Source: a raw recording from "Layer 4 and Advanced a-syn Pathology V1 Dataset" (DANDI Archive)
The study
Alpha-synuclein preformed fibrils, which seed Lewy-like aggregates, were injected into mouse primary visual cortex (V1), and neuronal calcium was imaged there in vivo, in layer 4 at 3-6 months after injection and in another mouse line at a later stage.

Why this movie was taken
It is a spontaneous activity run in live Scnn1a-Cre:GCaMP8s mouse 1302, 6 months after injection; the file does not say whether this mouse got fibrils or was a control. Two-photon imaging of GCaMP8s, a calcium indicator targeted mainly to layer 4 excitatory neurons; it brightens when they fire and does not label aggregates. Left: fluorescence, fixed contrast. Right: the same field as dF/F above each pixel's 30th percentile in this clip, 0% (black) to +144% (white); fine speckle is noise and embossed edges are tissue motion. Raw rate 10 Hz, 4 frames averaged, so 0.4 s per frame; 150 frames, 0 to 59.6 s, an excerpt (raw frames 2346-2945 of 3000). Frames rigidly aligned and smoothed; bleaching not corrected. Scale not recorded; the view may be rotated or mirrored.

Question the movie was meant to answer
Without a set visual stimulus, which cells in the field change in calcium signal, when, how often, and do they do so separately or together?

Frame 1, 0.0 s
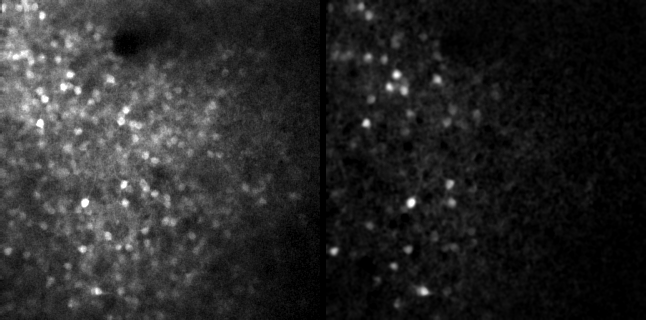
These are mainly layer 4 excitatory neurons of mouse V1. In the healthy circuit they receive thalamic input and one another's recurrent excitation, and pass activity to other layers, chiefly layer 2/3. When one fires, voltage-gated channels admit calcium, which GCaMP8s binds and reports as a brighter soma; the signal then fades as pumps and buffers clear the calcium, so each flash summarises one or several spikes. With no set stimulus, the recording asks which cells fire on their own and whether they do so together. Alpha-synuclein aggregates could alter this by damaging synapses or shifting excitability, but this mouse's treatment is unknown and aggregates are unlabelled.

At the opening a sparse subset is already active: roughly twenty somata stand clearly above their own baseline among many more labelled cells that sit near theirs. Three close neighbours are raised together, as are isolated cells far from them, so activity is not confined to one cluster. One frame cannot show whether they began together or are decaying from separate earlier events. The dark oval gap is probably a blood vessel. Beyond the densely labelled region the tissue is dim, probably from weaker expression or poorer focus, so its apparent silence says little about firing.

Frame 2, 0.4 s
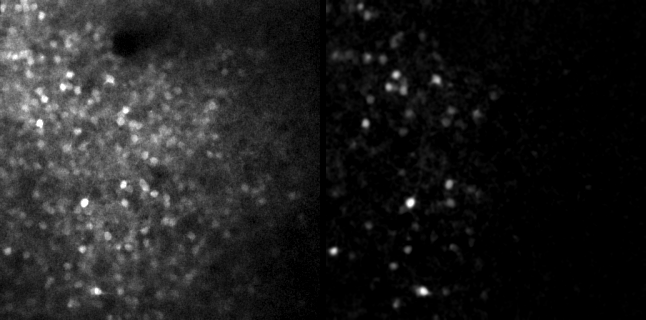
Most of the raised neurons hold their calcium signal for this 0.4 s and two brighten, so the apparent general fade is not clearance. Fluorescence drops by about 10% across the whole field, including dim tissue without resolved cells, which points to a brightness change rather than many cells falling silent at once. The three close neighbours, the isolated cell beside them and the pair deeper in the labelled region dim mostly in proportion to their surroundings. One member of the trio and one of the pair lose slightly more, which could be calcium starting to clear after earlier firing.

Two somata near the field edges brighten against this drop, from about 103 to 128% and 92 to 106% above baseline, so they probably fired again. The neuron a short distance from the trio also holds its level while the field dims, which fits continued firing. The brightest soma shows no fall, though it sits at the top of the display range. No silent cell switches on strongly.

Neighbours share this dimming because the whole field does, so parallel fading here says nothing about a common onset.

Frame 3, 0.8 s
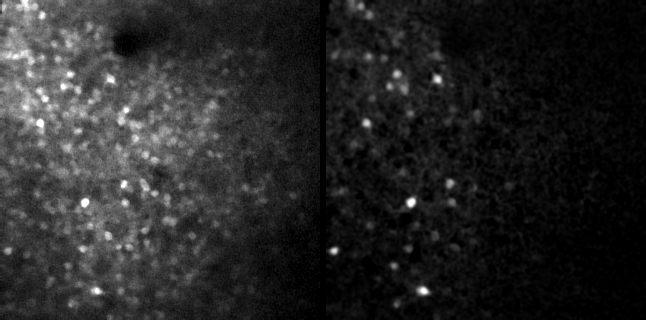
The three neighbouring neurons lose ground against their surroundings, the first sign that they are clearing calcium. The field brightens again by about 10%, yet the trio's signal stays nearly flat, so its contrast with nearby tissue falls. A uniform brightness rise would have lifted these cells too, so their relative loss fits clearance after earlier firing. One member of the pair and some weakly active cells toward the edge of the labelled region also lose contrast; the other member of the pair roughly keeps it.

The neuron a short distance from the trio and the isolated cell on the trio's other side brighten about as much as their surroundings, so both probably kept firing or began to clear later. The two edge somata that rose at 0.4 s stay high. Neighbours thus follow different time courses, and no silent soma switches on strongly.

The diffuse rise fills the spaces between somata. It could be shared activity in neuropil, the mesh of dendrites and axons, but the dim tissue brightens by nearly the same proportion, so a field-wide brightness shift is likelier.

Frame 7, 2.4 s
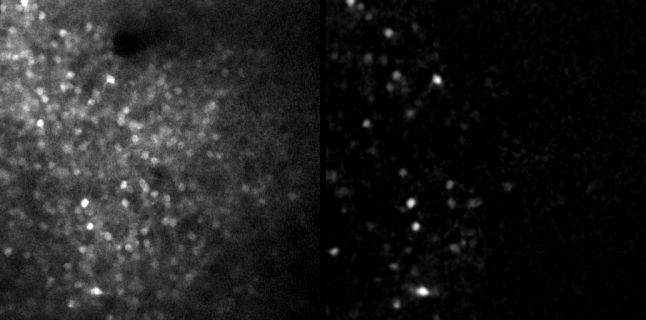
New neurons now join while much of the earlier set keeps clearing calcium, so the active group is turning over cell by cell. Just beside the brightest soma, a neuron climbs stepwise from about 1.2 s to 2.4 s. Its rise probably reflects repeated spikes adding calcium faster than it is cleared. A cell near the vessel and one at the field edge jump up together at 1.6 s. That near-coincidence could be shared input or chance. These somata stay raised as the dF/F background falls, so a brightness drift cannot explain them.

The trio continues to fade at unequal rates, with one member almost back to background. The neuron near it brightens at 1.6 s and stays high, which suggests further firing. The isolated cell on the trio's other side keeps its contrast with its surroundings until about 1.2 s and then declines, so it probably stopped firing later than the trio did. Even the brightest soma is lower by 2.4 s.

The diffuse signal has largely gone, in dim tissue too, leaving its source unresolved.

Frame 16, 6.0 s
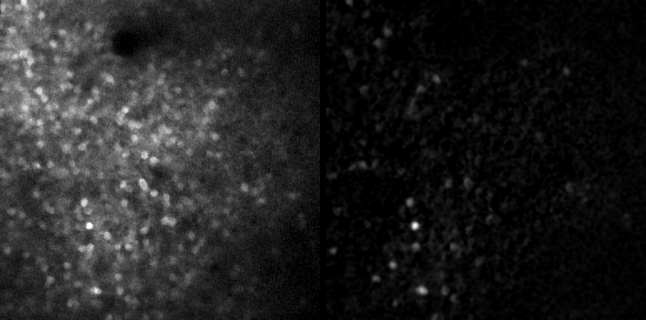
The active set is shrinking: most of the neurons raised at 2.4 s are clearing calcium, with only a few recruits. The bright neuron near the trio begins to fade after about 2.8 s and falls to a weak trace by 6.0 s, taking roughly two seconds to lose half its signal. That slow fall suggests tapering firing rather than one spike.

Two adjacent bright somata show that neighbours can fire independently. The upper one dips, peaks again near 3.6 s and then falls steadily. The lower one dips, then brightens again by 5.6 s while the background is low, which probably means a second bout of firing. It is now the strongest cell in the field. A soma near the wide edge neuron also fires again, rising from about 25% at 4.0 s to 68% above baseline by 5.6 s, while the wide neuron itself fades.

A small near-coincidence appears at 3.2–3.6 s: about four scattered neurons rise from near baseline to about 40–55% as the background stays level or falls. Most are fading by 4.8 s, while one beside the vessel-side cell lingers. Shared input or chance could align so few cells. The diffuse texture at 6.0 s spans the dim tissue, so brightness change or motion is likelier than neuropil activity.

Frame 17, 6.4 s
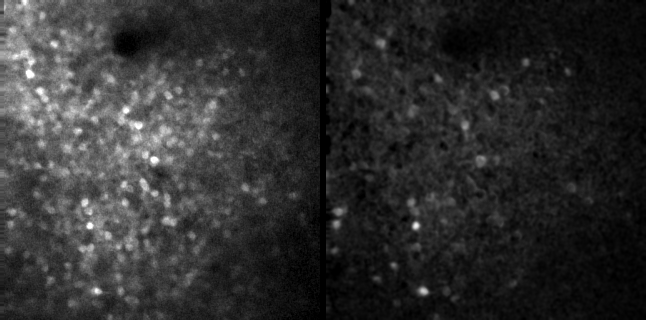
Several scattered neurons rise within one 0.4 s step, a larger near-coincidence than the one around 3.6 s, although the tissue moves at the same moment. A chain of three somata through the middle of the labelled region appears from near baseline to about 70% above it, along with others nearer the field edges. They are separated by cells that stay dark, so if this is firing, it is sparse co-recruitment rather than a spreading wave. A common input, perhaps thalamic or linked to arousal or movement, could produce it; in other work, arousal and running change baseline activity in mouse V1 (PMC5883328).

The caution is strong: the tissue jumps by about 1% of the field width, and crescent edges and dark soma-sized spots appear beside cells. Whole bright somata could also result from a focus shift. The diffuse rise is no evidence for neuropil activity, because fluorescence climbs by a comparable 10–20% in labelled and dim tissue. Persistence after the tissue settles would favour calcium.

The lower bright soma and the wide one near the edge stay high, so their earlier activity is not explained by this shift.

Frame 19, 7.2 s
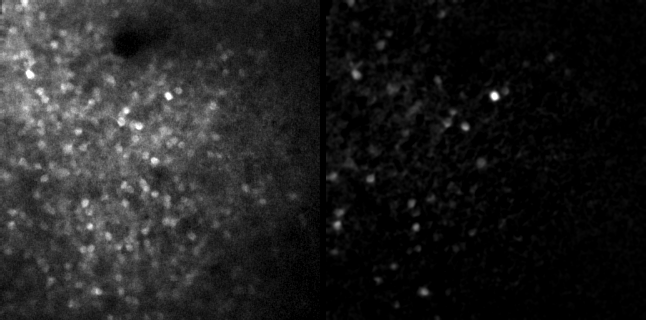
The persistence test now splits the 6.4 s group: a few neurons were truly firing and did so nearly together, while others were probably motion or brief, weak activity. In the chain of three, the soma nearest the vessel reaches the top of the dF/F range at 6.8 s and holds at 7.2 s while the background falls sharply, which suggests a strong burst with continued spiking. The middle soma and two neurons near the edge opposite the dim tissue also climb to over 90% above baseline at 6.8 s and stay well raised at 7.2 s. Four well-separated cells therefore share an onset to within about 0.4 s, as a common input could produce, although chance or a lingering focus change is not excluded.

The third chain soma only fades, consistent with a small calcium event or a focus change, and the weak somata toward the dim tissue are mostly lost by 6.8 s. The shared event is thus real but small.

Recruitment continues separately. Another soma toward the opposite edge rises from 6.8 s, and two adjacent somata lie raised beside the middle chain cell at 7.2 s. Meanwhile the lower bright soma and the wide one clear calcium.

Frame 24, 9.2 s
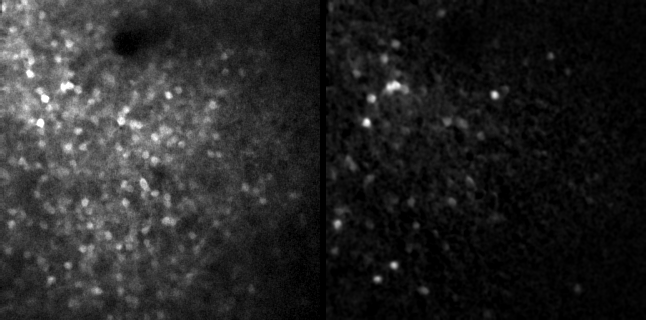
A local group of neurons now fires over an overlapping period, the clearest clustered recruitment so far. In the densely labelled region, an arc of touching somata emerges faintly at 7.6 s and climbs stepwise to 9.2 s, which suggests repeated spiking. Two nearby somata join at 8.0 s; one reaches a high plateau by 8.4 s while the other rises more gradually. A weaker pair on the vessel side follows. Haze between these cells grows while the dim tissue stays dark up to 8.8 s, so local neuropil or out-of-focus cells are likelier sources than the field-wide brightness shifts seen earlier. Shared or recurrent input could recruit such a cluster, but the staggered onsets cannot separate these.

The cluster is not alone: two neighbouring somata far from it strengthen from about 8.4 s. The vessel-side neuron from the 6.4 s group holds until 8.4 s, then clears calcium, and the middle chain cell has already faded. The active set has therefore moved to other neurons, without a field-wide burst.

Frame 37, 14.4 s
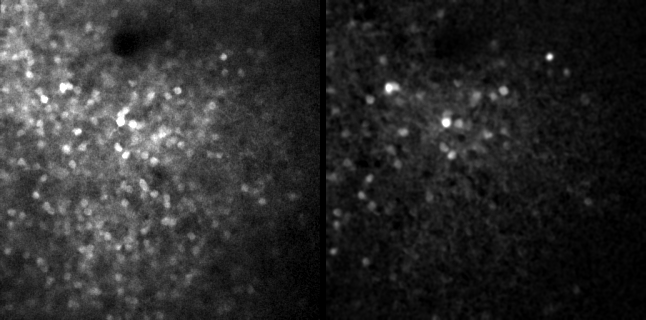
The arc has resolved into two touching neurons that fire for seconds while activity builds in a second group near the middle of the labelled region. The two somata stay at the top of the dF/F range from about 10.0 to 13.6 s, and only one has dimmed by 14.4 s. Calcium from a single burst should have largely cleared by then, so repeated spiking is likely, although saturation hides individual bursts.

The central soma climbs from a faint signal to near maximum between 10.8 and 12.8 s. Its neighbour and a pair just below it strengthen later and less, with haze between them at 14.4 s. This staggered recruitment fits local recurrent excitation or shared input, but proves neither.

Other cells follow their own timing. In one adjacent pair, one neuron fades as the other rises; the distant pair clears calcium by 12.0 s. A lone soma in the dim tissue brightens progressively from 10.8 s, so at least one cell there is detectably active.

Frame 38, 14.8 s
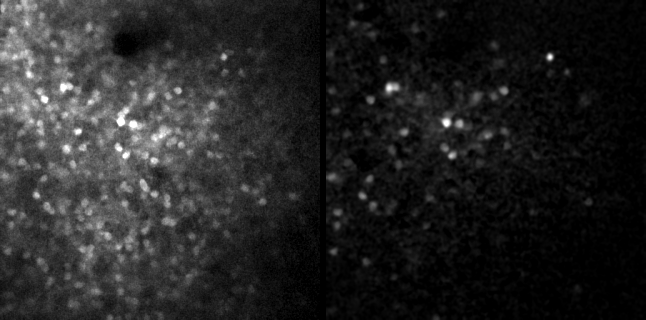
The active neurons mostly hold through a field-wide dip in brightness, and little calcium clearance is visible yet. Fluorescence falls by roughly 8–10% in labelled and dim tissue alike, and most somata dim by no more than that. The two touching neurons, the pair below the central soma and the adjacent pair toward the dim tissue all keep close to their contrast with their surroundings, and the central soma stays near the top of the dF/F range. The weak cell above it loses slightly more than its surroundings, so it may be clearing calcium.

The central soma's side neighbour holds or brightens slightly while everything around it darkens, so continued firing is likely. The lone cell in the dim tissue also keeps nearly all its signal. For neurons that have been bright for seconds, this steadiness fits ongoing spiking better than a group switching off together.

The haze between the central cells thins, but by about the same proportion as the dim tissue, so it gives no evidence that neuropil activity has dropped. One 0.4 s step is too short to tell slow clearance from a steady state.

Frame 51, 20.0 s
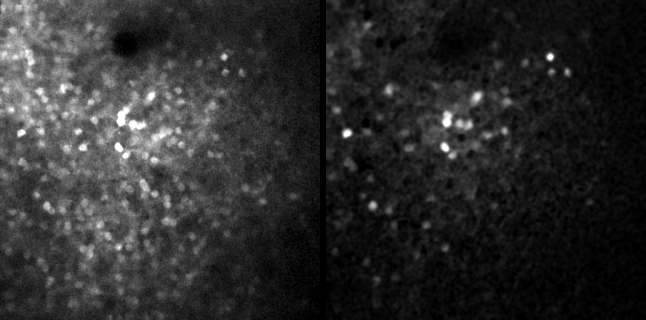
The central group recruits further, building on cells that were still active at 14.8 s. The central soma stays near maximum, while the weak cell above it dims, returns by about 16.0–16.4 s, dips, then strengthens to 20.0 s, suggesting separate bouts of firing. In the pair below, the upper member climbs from 17.6 s to near maximum by 18.4 s as the lower one later clears some calcium. A soma toward the vessel side rises over the same period, and another beyond the side neighbour joins gradually. Local haze grows too, more than the dim tissue brightens, probably from neuropil or out-of-focus cells, yet a soma-sized spot among them stays dark. Recruitment is therefore selective, as shared or recurrent input onto a subset could produce.

The two touching neurons fade over seconds. Far from the group, a soma near the opposite field edge appears by 19.2 s and reaches maximum by 20.0 s, suggesting a burst. The lone cell in dim tissue stays near maximum, and two neighbours join it at different times. The field-wide rise at 20.0 s makes the smallest gains uncertain.

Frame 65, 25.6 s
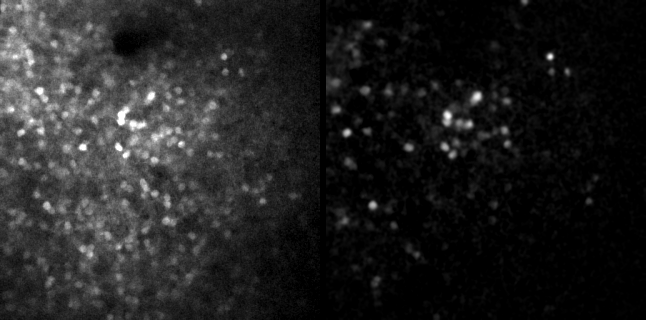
The central group keeps firing, but its leading cells change, which argues against one shared burst decaying. The once-weak upper soma reaches the top of the range beside the central soma by about 21.6 s. From about 24 s the central soma falls away while the upper one stays brighter to 25.6 s, probably through continued spiking as its neighbour slows. In the pair below, the lower member peaks near 21.2 s and dims, while the upper one dips from 22.0 s and recovers by 23.2 s, suggesting another bout. The two side cells dip too and recover, the nearer one reaching its highest level at 23.2 s before clearing calcium.

Between 20.8 and 22.0 s, the vessel-side soma, the soma near the opposite edge and a companion of the lone dim-tissue cell all strengthen. Shared input could link them, but a background rise inflates the coincidence. The companion soon fades; the other two outlast it. Another neuron flares at 22.8 s and nearly clears by 25.6 s, fitting a brief burst.

The sharp background drop exaggerates the final decline. Even so, a soma beyond the side cells brightens, so recruitment continues.

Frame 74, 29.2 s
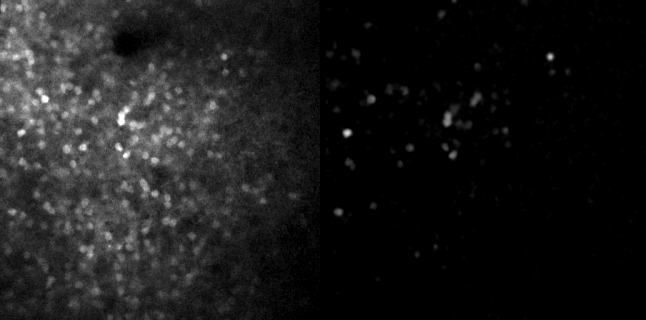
The central group is winding down unevenly, while individual members still fire in separate bouts. In the pair below the central soma, the upper neuron brightens at 26.8 s as the background falls, so a brightness shift cannot explain it. By 28.0 s it has faded and its lower partner flares, then also starts clearing calcium. This swap suggests separate bursts and repeats the pair's earlier offset, so any input they share does not drive them in step.

The once-weak upper soma dims with the central soma to 27.2 s, then both rise together at 27.6–28.0 s and fall again. The background moves the same way, but their brightening is more than twice as large, so both probably fired again. The lower partner of the pair and an edge cell rise over the same second, a loose local and distant overlap. The side cells and vessel-side soma mostly fade.

Far from the group, a new neuron near the opposite field edge appears at 26.4 s and peaks near 28.0 s. The other edge cell is high from 27.6 s and stays bright at 29.2 s against a dark background, probably with continued spiking. The lone dim-tissue neuron strengthens to 26.4–27.6 s and then declines, while its two companions brighten only weakly or briefly.

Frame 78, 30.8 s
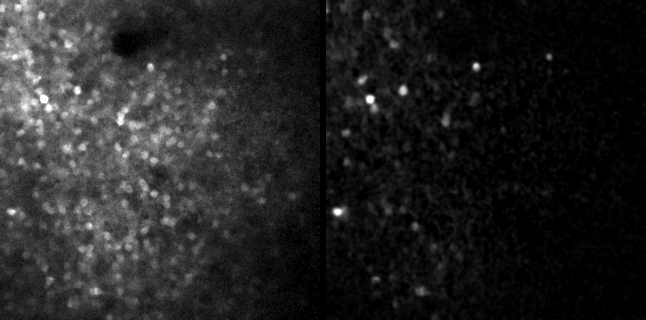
Activity switches within about a second from the central group to a scattered new set, a near-shared onset like the one at 6.4–6.8 s. After a general dimming at 29.6 s, two neighbouring somata in the bright labelled region, a soma near the vessel and a distant edge cell all strengthen over 30.0–30.4 s. One of the neighbours and the edge cell were already moderately raised, so for them this is a further bout. Their later courses differ: that neighbour saturates and holds while the other peaks at 30.4 s and starts clearing calcium. The vessel-side cell climbs to 30.8 s, and weaker cells join beside the neighbours from 30.4 s, so bursts probably differ in length.

Unlike 6.4 s, no sideways jump of the tissue accompanies the onset; only a slight shift comes later, at about 30.8 s. A focus change alone remains possible, but the new somata persist or grow while the central cells, the pair below them and the lone dim-tissue neuron fade against a rising background, which supports real calcium changes. Animal movement or arousal could provide common input, but neither was measured here. Fluorescence recovers more in the labelled tissue around the new cells than in dim tissue, which fits some neuropil activity on top of a brightness change.

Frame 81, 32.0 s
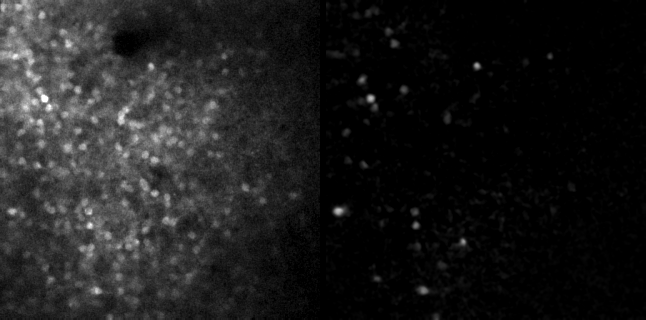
The neurons recruited around 30.0 s are now mostly clearing calcium, at unequal rates, so their near-shared onset has not become a sustained group event. The neighbour that had already peaked loses most of its signal by 32.0 s. The saturated one starts to come down from 31.2 s, its weaker touching partner fades, and the vessel-side soma declines more slowly, probably because it fired longer. The distant edge cell dims but remains among the brightest.

As these fade, a few neurons in the half of the labelled region away from the vessel become active. Two, one of them near the edge, are already rising together at 30.8 s and peak at 31.6 s at about 73% above baseline. A third emerges at 31.6 s and holds, and a fourth appears faintly at 32.0 s. One small paired onset followed by single ones suggests mostly separate firing rather than a second volley.

The background falls overall but unevenly, and at 32.0 s it is darker on the vessel side, which probably exaggerates the decline there and may flatter the latest recruits.

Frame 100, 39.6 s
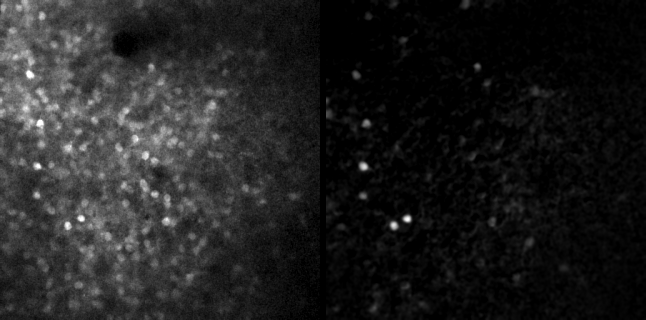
The field passes through its quietest stretch so far and then restarts through a handful of neurons, mostly one at a time. The set recruited around 30.0 s has largely cleared its calcium by about 34.4 s, with the edge cell lingering longest, to about 36 s. The low background exaggerates how empty the field looks, but even relative to their surroundings only a few cells remain raised at 35–36 s.

One soma runs against this decline. Faint at 32.0 s, it is strong by 33.6 s and stays bright to 39.6 s, even when the background drops at 37.2 s. Six seconds at or above that level suggests repeated spiking rather than one decaying burst.

Others join separately: a soma toward the vessel-side corner switches on at 35.6 s, peaks at 36.0 s and then partly fades, a weaker one emerges by 37.2 s and persists, and another strengthens at 39.2–39.6 s. Two close neighbours build together, but one leads from about 35.6–36.0 s and its partner nearly catches up by 39.6 s, which fits shared or mutual excitation without proving either. The texture at 38.4–39.6 s reaches dim tissue, so it is not evidence of wider recruitment.

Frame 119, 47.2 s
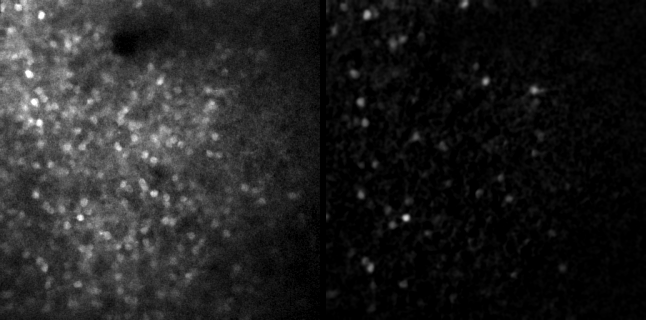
Activity spreads thinly: the strongest neurons wind down while several others become active at different times. The two close neighbours brighten to about 40.8–42.0 s, then decline over several seconds. That is slower than clearance after a single burst, so their spiking probably tapers off. By 47.2 s one has lost about two thirds of its signal while its partner stays bright, so any shared drive no longer holds them together. Another soma, bright at 39.6 s, fades steadily to near background by 46.0 s, while the weaker one between it and the pair persists.

The strongest recruit lies at the field edge next to the vessel: it climbs from about 30% at 39.6 s to 106% above baseline at 42.0 s, then slowly declines. A soma toward the vessel-side corner switches on at 42.0 s too and stays raised, with a hazy group nearby that later dims. Others along the edge opposite the dim tissue build more weakly between 40.8 and 46 s. Near the vessel, the lead passes from one neuron to its neighbour by 47.2 s. Background rises at 42.0 and 44.8 s inflate the weakest recruits, but these cells remain raised when it falls.

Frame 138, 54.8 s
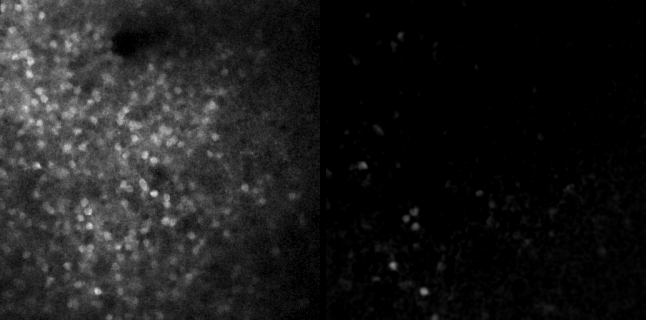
The long-active set mostly clears its calcium, and activity passes to other neurons in short, staggered bouts. The survivor of the earlier close pair stays bright to 49.6 s, then loses about half its signal by 51.2–51.6 s. It does not fall silent: it rebounds at 52.4 s and stays well above its surroundings to 54.8 s, so its spiking probably slowed rather than stopped. The scattered somata along the edge and those bordering dim tissue mostly fade over the same seconds.

From about 50.8 s haze and several weak somata appear in the vessel-side corner while dim tissue stays dark, fitting local neuropil or out-of-focus activity. One neuron there flares at 52.4 s and is nearly gone by 53.6 s, a probable brief burst. In the touching pair near the vessel, the lead passes from one cell to the other before both fade.

The steep background drop at 53.6 s exaggerates the quiet. Yet two neurons far from the vessel, rising since about 52.4–52.8 s, hold through it and are strong at 54.0–54.8 s, when two neighbours of the old survivor also join it. An uneven background may flatter these gains, and distorted outlines elsewhere suggest motion.

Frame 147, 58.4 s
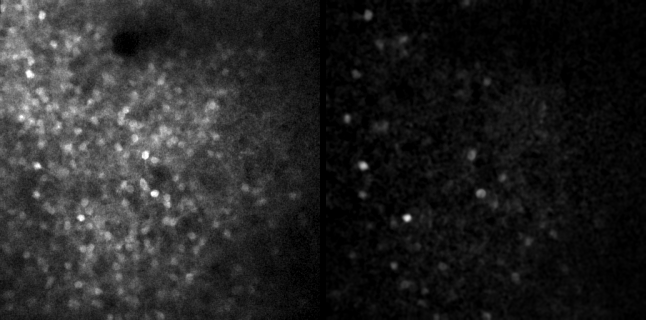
A local trio stops being active together: one member keeps firing while its two neighbours clear calcium. All three were raised at 54.8 s, but by 56.0 s one leads and the others are fading. It stays clearly raised when the background falls at 56.8 s, then climbs from about 50% to 113% above baseline by 58.4 s, probably through further spiking. A soma near the edge opposite the dim tissue brightens from 54.8 s and holds through that drop too, peaking near 57.6 s, while the two neurons that strengthened at 54.8 s decline.

Near the centre of the labelled region, two close somata flare at 56.0 s and fade, probably after brief bursts. A neighbour that had dimmed re-brightens by 57.2 s, and another gathers strength by 58.4 s. Several cells along the edge and toward the vessel-side corner also strengthen late. The field-wide rise inflates their gains, but the strongest stand out in raw fluorescence too. Activity remains sparse and staggered.

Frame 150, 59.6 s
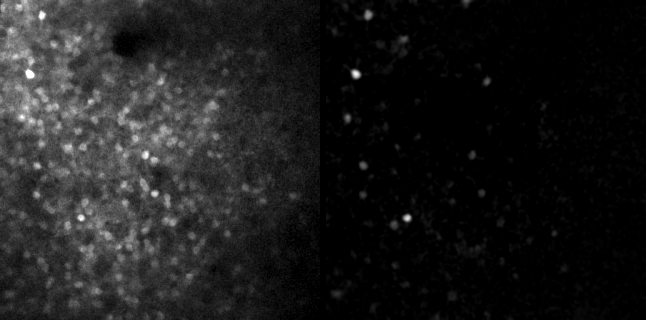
The clip ends with firing still being handed between individual neurons. One soma in the bright labelled region, near the edge opposite the dim tissue, jumps from weak at 58.4 s to strong at 58.8 s and is at the top of the dF/F range by 59.2 s. It holds most of that as the background falls sharply, and it brightens in raw fluorescence too, so this is probably a fresh burst with continued spiking. Another soma along that edge fades steadily over the same second, probably clearing calcium.

The trio's leader peaks at 59.2 s and only begins to dim at 59.6 s, while a close neighbour brightens by 59.2 s and keeps its contrast as the background falls, a probable new bout out of step with it. The central pair dims, but the background drop exaggerates this and the apparent final quiet.

Across this minute, a sparse, changing subset of neurons fires in mostly staggered bouts, sometimes overlapping locally, with no field-wide burst seen. The number raised at once nevertheless swells and shrinks over tens of seconds, more than independently timed cells would give, so a slow shared influence or a slow focus drift is likely. Without known treatment or a comparison, this cannot be tied to alpha-synuclein.

